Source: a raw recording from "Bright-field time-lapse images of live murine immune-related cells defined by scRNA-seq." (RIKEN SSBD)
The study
Single live mouse cells were filmed in bright field, then isolated by an automated cell picker and profiled by single-cell RNA sequencing, which gave each cell its type. One set covers three cell lines (T cell, leukemia, hematopoietic progenitor); the other covers primary peripheral blood mononuclear cells (CD4+ T, CD8+ T and B cells).

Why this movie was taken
It is one recording of many in a collection linking label-free movies to sequencing-defined cell types, and was not chosen for any event. It shows one primary blood B cell; any other cell in view would be of unknown type. No treatment, stimulus or control is recorded; medium, temperature and substrate are unknown. Nikon Ti2-E inverted microscope, 20x objective, transmitted light, one focal plane. Grey level is optical contrast and depends on focus; there is no reporter. 30 frames, 1 min apart, 0 to 29 min. The field is 32 x 32 µm, enlarged 4x (bicubic) from 100 x 100 to 400 x 400 pixels (0.08 µm per pixel as shown), so fine detail is limited. Contrast is fixed; no frames were dropped or averaged. The crop appears to be re-centred on the cell in each frame (inferred), so travel cannot be read.

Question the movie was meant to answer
What do the outline, size and internal bright-field texture of this B cell look like from minute to minute, and do any of them change over 29 min?

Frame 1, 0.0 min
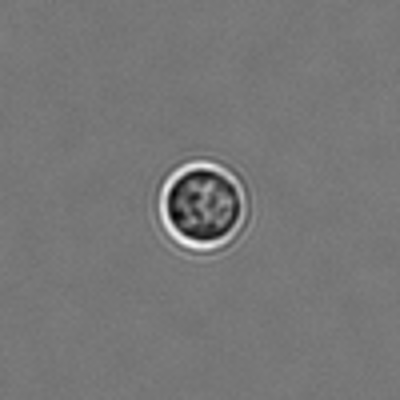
This is a single primary mouse B cell, identified by its later RNA profile, and it sits alone as a nearly perfect sphere about 6 to 7 µm across, depending on where in the bright edge ring the membrane lies. That is the size expected of a small, resting blood lymphocyte; activated blasts are usually clearly larger. In such cells a nucleus packed with clumped heterochromatin fills most of the volume, leaving a thin rim of cytoplasm with a few mitochondria and little secretory machinery. The coarse mottling across the interior therefore probably comes mostly from chromatin clumps, with rim organelles overlapping them, although unstained contrast at one focal plane cannot separate the two.

Cortical actin under the membrane normally holds an unattached lymphocyte round, while chemokine or antigen signals, or an adhesive surface, can make it polarise, ruffle and crawl. Here the smooth outline shows no leading edge, uropod or bleb, so the cell is unpolarised at this moment. The intact edge and absence of blebbing give no sign of death, but cannot prove viability. With no stimulus recorded, the movie asks whether this shape, size and texture hold steady or are remodelled over 29 minutes.

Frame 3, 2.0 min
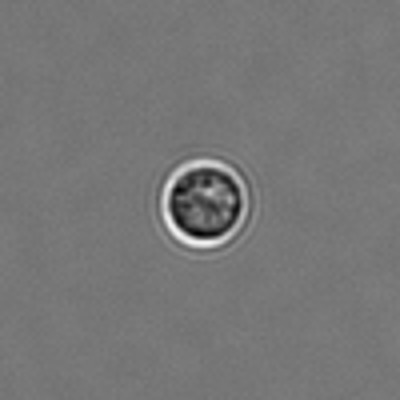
The B cell keeps its size and stays close to round, with one flank slightly straightened at 1 minute, while its internal pattern is largely rearranged: the central dark clumps seen at the start are gone, and dark patches now lie near one edge with an oblique dark band across the middle. Only a faint likeness survives between 1 and 2 minutes. Chromatin in interphase nuclei usually shifts only a fraction of a micrometre in a minute, so wholesale remodelling of the nucleus is unlikely. More probably the whole cell is turning, bringing different chromatin clumps and rim organelles into the focal plane. Thermal motion alone could turn a free sphere this size by tens of degrees per minute in watery medium. If so, the cell is at most loosely held by the substrate.

Nuclear rotation within a still cell or organelle movement in the thin rim could contribute, and a small focus shift would also alter the mottling. No patch can be followed securely across one-minute gaps, so rotation remains an inference. The cortex has formed no lasting protrusion, and the cell remains unpolarised.

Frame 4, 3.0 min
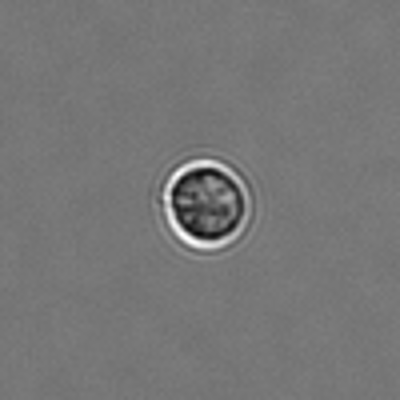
The B cell's outline departs from a circle more clearly than the faint straightening at 1 minute: one flank is a little flattened and the cell is about 7 to 8% longer than wide, while its overall size is unchanged. On the opposite side, a tiny dark spot sits just outside the membrane, where the bright edge ring is locally disturbed. The spot could be a short, actin-supported surface projection. Lymphocytes carry microvilli, roughly 0.05 to 0.5 µm thick in other work [PMC7516127], so a thin one would barely register here. A small vesicle or a particle touching the cell would look similar, and one frame cannot decide between them.

The flattening could reflect a small local change in cortical tension, or a slightly non-spherical cell turning to show a different profile. The interior has changed again, with a broad dark band now lying across the lower middle. If this is the earlier oblique band, it has tilted, as rotation would predict, but its identity is uncertain. Neither edge change yet amounts to polarisation: the cell has no leading edge or uropod.

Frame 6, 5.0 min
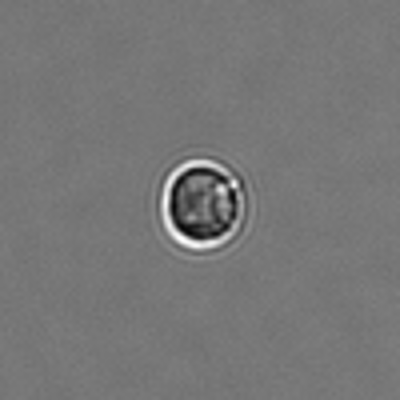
The B cell now shows its clearest internal asymmetry so far: a curved dark line sets off a paler crescent along one flank. At 4 minutes the cell had been round again and had kept part of the 3-minute pattern, including a fainter trace of the dark band, so it had probably turned only a little before this abrupt change. The line could be the edge of an off-centre nucleus, with the crescent being the thicker side of the cytoplasm, where lymphocytes usually keep the centrosome, Golgi and many mitochondria. That flank has looked somewhat paler since the start, so uneven illumination probably adds to the crescent, though not to the line. A turning cell would show such a view only when seen side-on, which fits its sudden appearance and the slightly oval profile. A fold in the nucleus or a real shift of cytoplasm to that side would look similar.

Beside the crescent, a bright spot with a dark fleck outside it interrupts the edge, and a second bright spot lies just inside. The edge spot resembles the one at 3 minutes, which was on the opposite flank and absent at 4. Rotation could have carried one surface projection or attached particle around, but a new vesicle or small protrusion is equally possible. The cell has still formed no leading edge or uropod.

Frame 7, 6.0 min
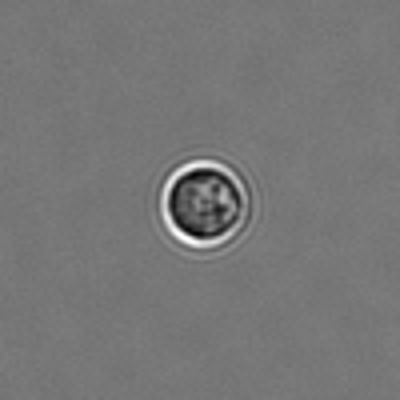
The B cell rearranges its interior again within a minute: the curved dark line has gone, and two compact dark spots, each somewhat under 1 µm, now lie beside or within a pale zone on the flank that held the crescent. If this is still the thicker side of the cytoplasm, the spots could be clustered mitochondria or lysosomes, but chromatin clumps at the edge of the nucleus would look much the same. The pale zone staying on that flank says little about how far the cell turned, because this side has looked paler since the first frame, as uneven illumination would make it. The inner detail is no more alike than in unrelated frames, so turning, organelle movement and a focus shift all remain possible.

The surface spot has vanished: a projection may have retracted or turned out of focus, or a particle may have detached. The cell is nearly round again, with only a faint corner on the pale flank, so the oval profile at 5 minutes did not begin lasting polarisation.

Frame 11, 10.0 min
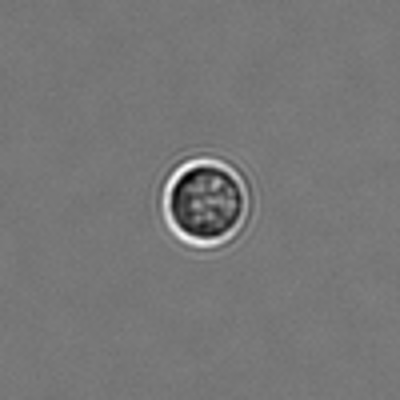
The B cell holds its size and returns to a round, unpolarised outline, while its interior alternates between brief continuity and abrupt change. From 6 to 7 minutes the upper of the two dark spots stays almost in place, so the cell probably turned little in that minute. This is the best candidate yet for a structure followed between frames. The pattern is then replaced and the profile becomes slightly oval at 8 minutes, but that shape does not last.

At 9 minutes a very bright, paired patch nearly 2 µm long appears just inside the flank roughly opposite the earlier pale zone, bordered by dark bands. It could be a cytoplasmic pocket beside an indented nucleus, or refractile vesicles, briefly focusing light. A faint pale streak in that area at 8 minutes may be the same structure. By 10 minutes only even mottling remains, which favours intermittent turning through the focal plane over lasting reorganisation, though rapid vesicle movement or a focus shift remains possible.

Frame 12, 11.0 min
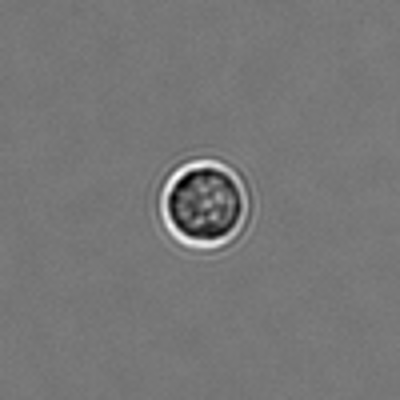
The B cell stays round, unpolarised and the same size, while its interior keeps an even mottling for a second minute. The individual patches do not stay put: small pale spots, roughly half a micrometre across, are now spread through the middle and lower part of the cell, and none can be matched securely to those at 10 minutes. Similar texture with a new arrangement is what a turning nucleus full of chromatin clumps would give, though rim organelles moving above or below it, or a slight focus change, could also reshuffle the spots.

Neither the pale crescent nor the bright paired patch has returned. The thicker cytoplasm may now lie above or below the nucleus, out of profile, but this is a guess. The outline is very slightly angular, which is too small a change to show cortical remodelling. The heavier dark edge on one flank persists while the interior changes, so it may reflect uneven illumination instead of a cytoplasmic structure.

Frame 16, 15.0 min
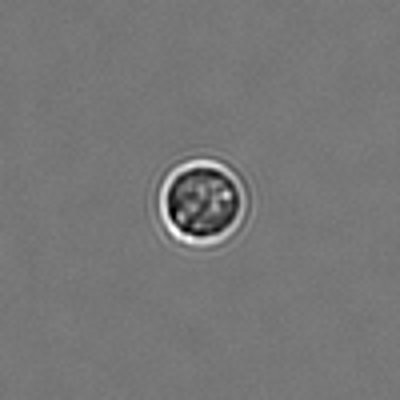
The B cell stays the same size and essentially round, while its interior passes from partial continuity to a new arrangement. Between 11 and 12 minutes the dark zones along two parts of the edge and most central pale spots stay in place, so the cell probably turned little. The pattern is then replaced, and by 15 minutes an oblique dark band crosses the cell, with bright spots just inside opposite flanks. Rotation bringing a nuclear fold or chromatin clumps into focus could produce this, as could moving organelles or a focus shift.

The edge is disturbed on one flank at 13 minutes, then near the opposite flank at 14 and 15, the first such feature to last two frames in about the same place. A small projection, membrane fold or attached particle could cause it, but no leading edge forms.

The heavy dark edge noted at 11 minutes persists through 14 while the interior changes beneath it, and lightens only at 15. A dark side that outlasts several changes of pattern is still best explained by uneven illumination, with some cell structure near that flank probably accounting for the change at 15.

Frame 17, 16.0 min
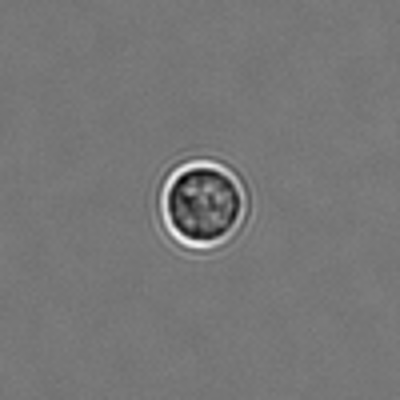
The B cell smooths its edge and becomes more nearly circular, with no clear change in size. The disturbed flank seen at 14 and 15 minutes is now an even curve, and the slight flattening there has gone. A small projection or membrane fold may have been drawn back into the cortex, a particle may have detached, or the cell may have turned that site out of profile. Whichever it was, the feature lasted only about two frames and led to no protrusion or polarity.

Inside, the oblique dark band and the brightest spot near the opposite flank are gone, leaving softer, more even mottling. A pale spot near the smoothed flank and a dark patch off-centre have rough counterparts at 15 minutes, but each lies about half a micrometre away and in a different direction, and the pattern as a whole is no more alike than in unrelated frames. The interior has therefore been replaced, so the edge feature may simply have turned out of sight. A slight focus shift could also soften the texture.

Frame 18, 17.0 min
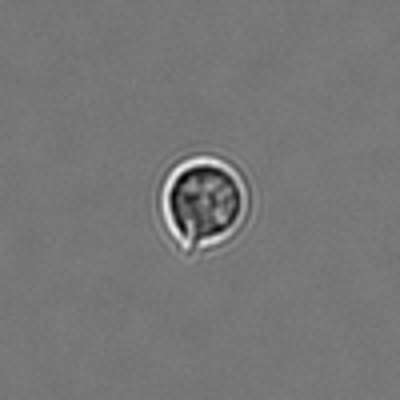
The B cell breaks its round outline with a pointed projection, the strongest shape change so far. The tip reaches roughly 0.6 µm beyond the former edge, on the flank that was disturbed at 14 and 15 minutes, and the adjoining side straightens, giving a slight teardrop profile while the body keeps its size. Inside, the dark patch, a smaller dark spot and several pale spots stay within about 0.2 µm of their places at 16 minutes, the closest match between neighbouring frames so far. The cell therefore hardly turned, and the projection probably formed or arrived in place.

Actin could be pushing out a narrow spike or ridge, or myosin could be drawing the cortex into a small tail. The sharp point fits these better than a rounded pressure-driven bleb. A bright streak about 2 µm long runs inward from the tip, ending near a pale spot seen at 16 minutes. It could be a membrane fold, or a filament or rod-like particle lying across the cell, so an attached object remains possible. One frame cannot establish polarisation, which would require the asymmetry to persist.

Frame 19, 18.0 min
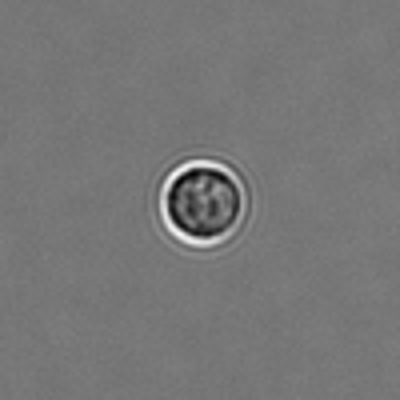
The B cell is smoothly round and unpolarised again, with its body size unchanged, so the projection lasted less than two minutes and did not start polarisation. The tip and the inward streak vanished together, and the straightened flank became an even curve. They may therefore have been parts of one structure, such as a membrane ridge or fold that the cortex pulled flat. Actin-based spikes in other cells can retract by a micrometre well within a minute. A rod-like particle could also have detached, although none is visible nearby.

Turning could hide the projection too, but a tip that far out would need a tilt of roughly 35° to leave the profile. Inside, the dark spot near the centre stays roughly in place, while the other dark patch now lies closer to the former projection. If these are the same structures, a smaller turn is likelier and favours retraction or detachment. However, the pale spots have rearranged, so the match is insecure.

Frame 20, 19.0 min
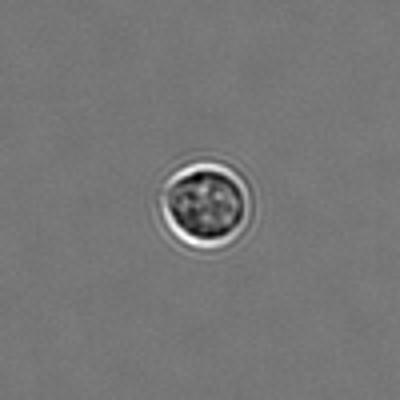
The B cell forms a blunt corner on one flank, a minute after being smoothly round, without clearly enlarging. The bright edge ring breaks there and the dark inner rim is missing over nearly 2 µm, while the flank on one side of the corner straightens. Such weak edge contrast would fit a thin, wedge-shaped protrusion or fold, where the surface slopes gently instead of curving away steeply. Actin could be pushing the membrane out, or a small pressure-driven bulge could be starting. The corner reaches only about 0.4 µm beyond a circle, less than the spike at 17 minutes.

Inside, most of the dark spots and the main pale spots keep their arrangement from 18 minutes, each shifted by about 0.1 to 0.5 µm. The cell therefore turned little, so the corner is probably a new deformation of the surface and not an existing feature carried into profile. Together with the projection that appeared at 17 minutes over an equally steady interior, this favours an intermittently active cortex, although a particle touching the edge cannot be ruled out. Polarisation is still unproven.

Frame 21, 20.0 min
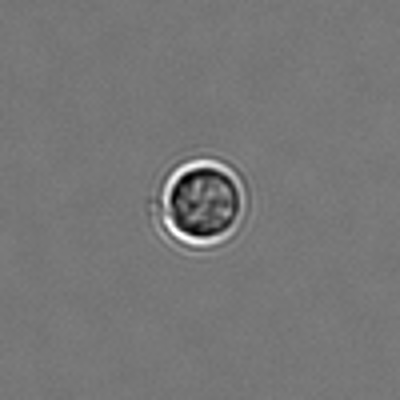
The B cell loses its blunt corner within a minute and is round again. The dark rim has re-formed where it was missing, and the profile, about a tenth longer toward the corner at 19 minutes, is now nearly equal in all directions. Cortical tension pulling in a shallow bulge or fold would do this, and nothing suggests lasting polarisation.

A faint thin structure now lies just outside the same flank, reaching about 1 µm beyond the bright edge ring, which dims where the two meet. It could be a fine actin-supported projection, a membrane strand left as the corner withdrew, or an attached particle. It sits roughly 25° around the edge from the old corner, so the two may not be the same structure. A pale spot near the opposite edge seems to stay in place, which argues weakly against a simple in-plane turn, but most of the mottling has rearranged. Edge disturbances on this flank at 19 and 20 minutes hint at a persistent surface feature.

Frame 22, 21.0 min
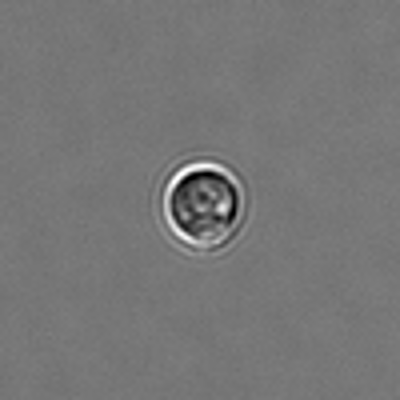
The B cell bulges into a blunt corner again while keeping its overall size, this time about a quarter-turn around the edge from the thin strand seen at 20 minutes. The dark inner rim is missing there over roughly 2 to 3 µm, the flank on one side is straightened, and a pale, faintly banded cap fills the gap. This resembles the corner at 19 minutes and would fit a shallow, organelle-poor bulge or thin fold, formed where actin pushes outward or the cortex locally weakens.

The strand has gone and its flank is smooth, which weakens the idea of a surface feature fixed at that site. The cell could have turned and carried one feature to the new position. A bright spot now near an adjacent edge lies about 0.6 µm from the nearest pale spot at 20 minutes, and the interior as a whole is no more alike than in unrelated frames, so nothing inside shows how far the cell turned. A separate, short-lived cortical deformation and a turning surface feature are both possible. No lasting polarity is established.

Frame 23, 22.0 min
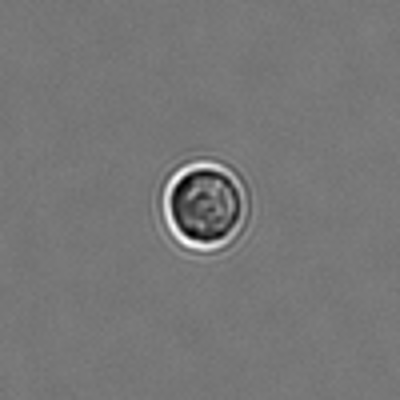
The B cell re-forms a continuous dark rim across the corner seen at 21 minutes, again within a minute and with little change in body size. The profile stays very slightly longer in that direction, with a faint point in the rim and a somewhat straight flank beside it, so the deformation may be settling instead of being fully erased. A shallow bulge whose cortex has been rebuilt and is pulling inward would do this. In blebbing cells, actin and myosin reassemble under the membrane within about a minute, but neither is visible here. A thin fold tilting out of profile remains possible.

The interior is replaced: the bright spot near the adjacent edge is gone, and a thin pale arc now follows that flank, with a curved dark band near the centre. The arc could be rim cytoplasm beside the nucleus. With no secure match inside, turning cannot be excluded. The cell has still established no lasting polarity.

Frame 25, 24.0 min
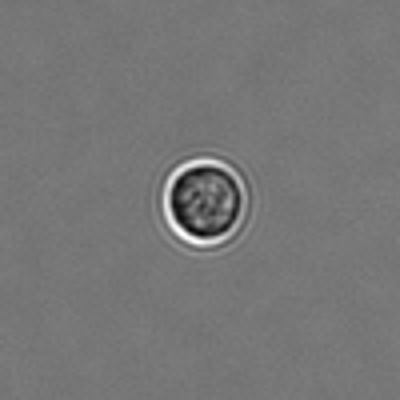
The B cell lengthens by about a tenth at 23 minutes, then is smoothly round again by 24, with no clear change in size. The long axis at 23 is the same one along which the cell was faintly stretched at 22. Beside its extended end the bright ring breaks over about 1.5 to 2 µm, with a small bright spot and a dark fleck at the gap and a straightened flank beside it. The gap resembles the small edge feature at 5 minutes more than the broad corners at 19 and 21. A short actin-supported projection, a small membrane fold or an attached particle could cause it.

Inside, much of the pattern on the side away from the gap carries over from 22 to 23, shifted by about half a micrometre. From 23 to 24, a dark spot off-centre, another nearer the centre and a pale spot by one edge stay roughly in place, though the texture softens. If those matches hold, the cell turned little over both minutes, so the stretch and gap probably formed and recovered in place, by cortical deformation or a particle coming and going, and were not rotated through the profile. Recovery within a minute again leaves the cell unpolarised.

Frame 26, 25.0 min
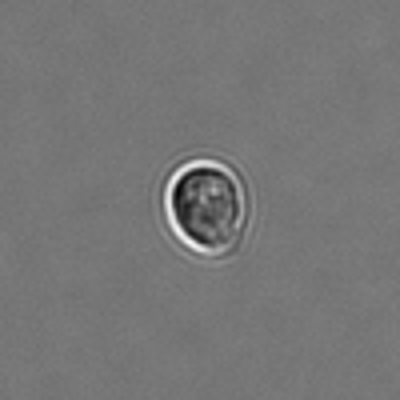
The B cell now changes shape as a whole, going from round to egg-shaped within a minute. Its long axis is roughly a fifth to a quarter greater than its short axis, and the body narrows as it lengthens, with little change in projected area. This suggests redistribution of existing volume more than swelling.

At the blunt, extended end the dark inner rim is missing over about 2 µm, leaving a pale, finely mottled cap with a small bright spot and notch at one side. The cortex could be weakened there, letting myosin tension elsewhere squeeze cytoplasm into a broad bulge, or actin could be pushing out a thick protrusion. The notch may mark a fold or neck where bulge and body meet. The cap resembles those at 19 and 21 minutes, but here one long flank is also flattened.

The interior has rearranged too, so an already elongated cell turning side-on remains possible. This could be early polarisation, but only persistence would show it.

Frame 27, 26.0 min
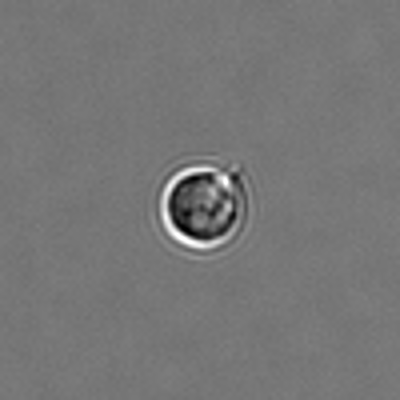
The B cell loses its egg shape within a minute and is nearly round again, with similar projected area, so the elongation at 25 minutes did not start lasting polarisation. Where the pale cap was, a continuous dark rim now lines the edge, as expected if the cortex rebuilt there and pulled the bulge in. An elongated cell turning end-on would also look round.

About a quarter-turn away, the edge ring breaks at a very bright spot about 1 µm across, with a dark fleck and a fainter pale spot outside it, reaching roughly 0.7 µm past the ring. This repeats the pairing at 5 and 23 minutes more strongly, and suits a compact projection, fold or bound vesicle or particle. Its recurrence modestly favours one lasting surface feature turning in and out of profile, perhaps the notch at 25 minutes, over separate protrusions. Inside, a rounded pale area bordered by dark spots is new, so turning fits, though no structure can be matched securely.

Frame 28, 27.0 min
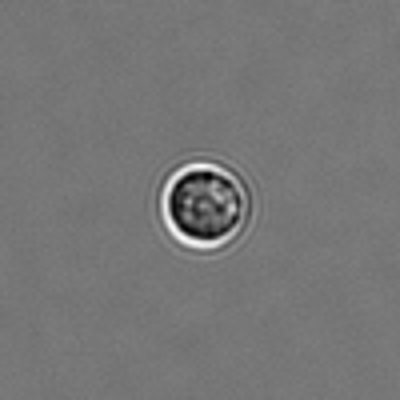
The B cell closes the gap in its edge within a minute and is round again, with no clear change in size. The bright spot and the fleck outside it have gone, and a continuous dark rim now lines that flank, which is still very slightly straight. The cell may have drawn a small projection or fold back into its cortex, or a bound vesicle or particle may have detached, though none is visible nearby.

Hiding something that reached 0.7 µm past the edge would take a tilt of roughly 35°. On the same side of the cell, a bright spot by the edge, a dark spot just inward and a pale streak toward the old projection have likely counterparts, displaced by about 0.3 to 0.6 µm in roughly the same direction. If these matches hold, the cell turned by less than that and retraction or detachment is likelier. The evidence is weak, however: the interior as a whole is no more alike than in unrelated frames, and the rounded pale area is replaced by a smaller pale centre in a dark ring. One lasting feature turning out of profile therefore remains possible, as does organelle movement.

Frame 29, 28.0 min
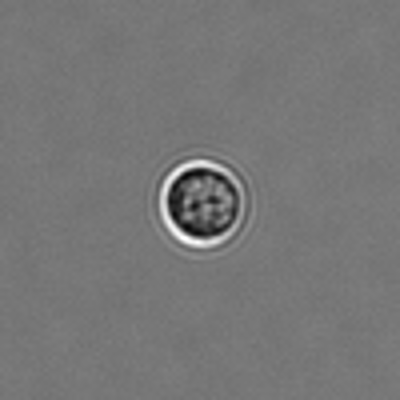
The B cell stays smoothly round for a second minute and evens out the slightly straight flank left at 27 minutes, with no clear change in size. The projection or particle seen at 26 minutes has not reappeared, so that disturbance left no lasting protrusion or polarity.

The interior is partly rearranged. The bright spot by the edge, the pale streak and the dark ring with its pale centre are gone, and two compact dark spots now lie about 1.6 µm apart near the middle. They may be the dark spot and one side of the dark ring from 27 minutes, each displaced by well under 1 µm. A modest tilt would do this, bringing chromatin clumps nearer the centre of view, but organelle movement or a focus shift could too.

A dark zone about 1 µm wide lines one flank, about as dark as at 27 minutes. That side has looked darker since the start while the interior pattern changed many times, so the zone probably owes much to uneven illumination, with peripheral chromatin or crowded rim organelles perhaps deepening it.

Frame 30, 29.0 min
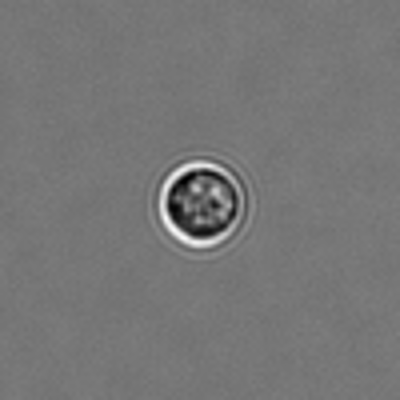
The B cell ends the movie much as it began: small, essentially round and unpolarised, with no clear change in size. One flank has straightened very slightly, well within the range of earlier brief shape changes.

Its interior is partly rearranged. One of the two central dark spots appears to persist, shifted by only about 0.4 µm, while the other has faded or broken up. Two pale spots about 1.6 µm apart now lie near the persisting one, and the dark zone along one flank is interrupted by a paler patch. A modest tilt moving chromatin clumps and rim organelles through focus would fit, though organelle movement or a focus shift could contribute.

Over 29 minutes, size is the stable property, the outline deforms briefly and recovers, and internal texture changes most. That suits a loosely held resting lymphocyte whose cortex keeps restoring a sphere, but neither cortical activity nor attached particles can be confirmed without labels.

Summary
This mouse B cell behaves like a small, resting lymphocyte held near a sphere, normally the work of cortical actin and myosin tension. It stays about 6 to 7 µm across throughout, and much of its mottling probably comes from a chromatin-dense nucleus overlapped by organelles in a thin cytoplasmic rim. That mottling usually rearranges within minutes, perhaps because a loosely held cell turns through the focal plane. Clear continuity in some minutes (3 to 4, 6 to 7, 11 to 12, 16 to 17, 18 to 19 and 22 to 23 min) shows the change is intermittent. One side looks paler throughout, probably from uneven illumination.

The outline departs from a circle only briefly: a small edge spot and oval profile at 5 min, edge disturbances at 13 to 15, a pointed projection at 17, blunt corners at 19 and 21, a slight stretch with an edge gap at 23, an egg shape at 25 and a bright edge spot at 26. Each largely recovers within one or two minutes, and the cell is nearly round from 27 to 29 min. No lasting leading edge or uropod forms, so polarisation never becomes established.

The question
The movie answers the question partly. Size is clear: the cell shows no obvious growth or shrinkage between 0, 10, 18, 24 and 29 min, though the bright edge ring limits precision and volume is not measured. The outline is usually a smooth circle, as at 0, 10, 18 and 24 min, but changes briefly, most strongly at 17 and 25 min. Internal texture changes most, from coarse clumps at 0 min to even mottling at 10, two dark patches at 18, finer mottling at 24 and bright spots at 29. The movie cannot say whether turning, organelle movement or focus causes this. Three other B cells and one CD4+ T cell from the collection lose their pattern about as fast, so rapid change is not peculiar to this cell or shown to be specific to B cells.

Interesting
1. The larger outline changes cluster between 17 and 26 min. The projection at 17, the corner at 19 and the stretch at 23 appear while the interior stays partly or largely in place, so they are probably changes at the surface and not old features turned into view. From 21 to 25 min the outward changes fall on much the same side. The cortex may have become intermittently active, perhaps as the cell sensed the substrate. Another B cell in the collection deforms far more, at least 15% longer than wide in 8 of 30 frames against 1 of 30 here. Confidence is low to moderate; filming many cells every few seconds with an F-actin reporter, with and without actin or myosin inhibitors, would test it.

2. The dark inner rim disappears or thins at the deformed edge at 19, 21, 23 and 25 min, then re-forms within a minute. This could be local cortical weakening and repair: in Arp3-depleted T cells blebs expand in about 19 s and retract in about 32 s [PMC7028084], so a whole cycle could fit between frames. A thin fold or a tilting cell would look similar. Confidence is low to moderate; membrane and myosin labels imaged in three dimensions would distinguish them.

3. A bright spot paired with an outer dark fleck recurs at the edge at 5, 23 and 26 min. It could be one surface projection or bound particle carried around by rotation, or separate events. Similar edge flecks appear on the more deformable B cell, which makes a feature of the cell surface somewhat likelier than a stray particle. Confidence is low; fast three-dimensional imaging with membrane and nuclear dyes would track it against cell rotation.

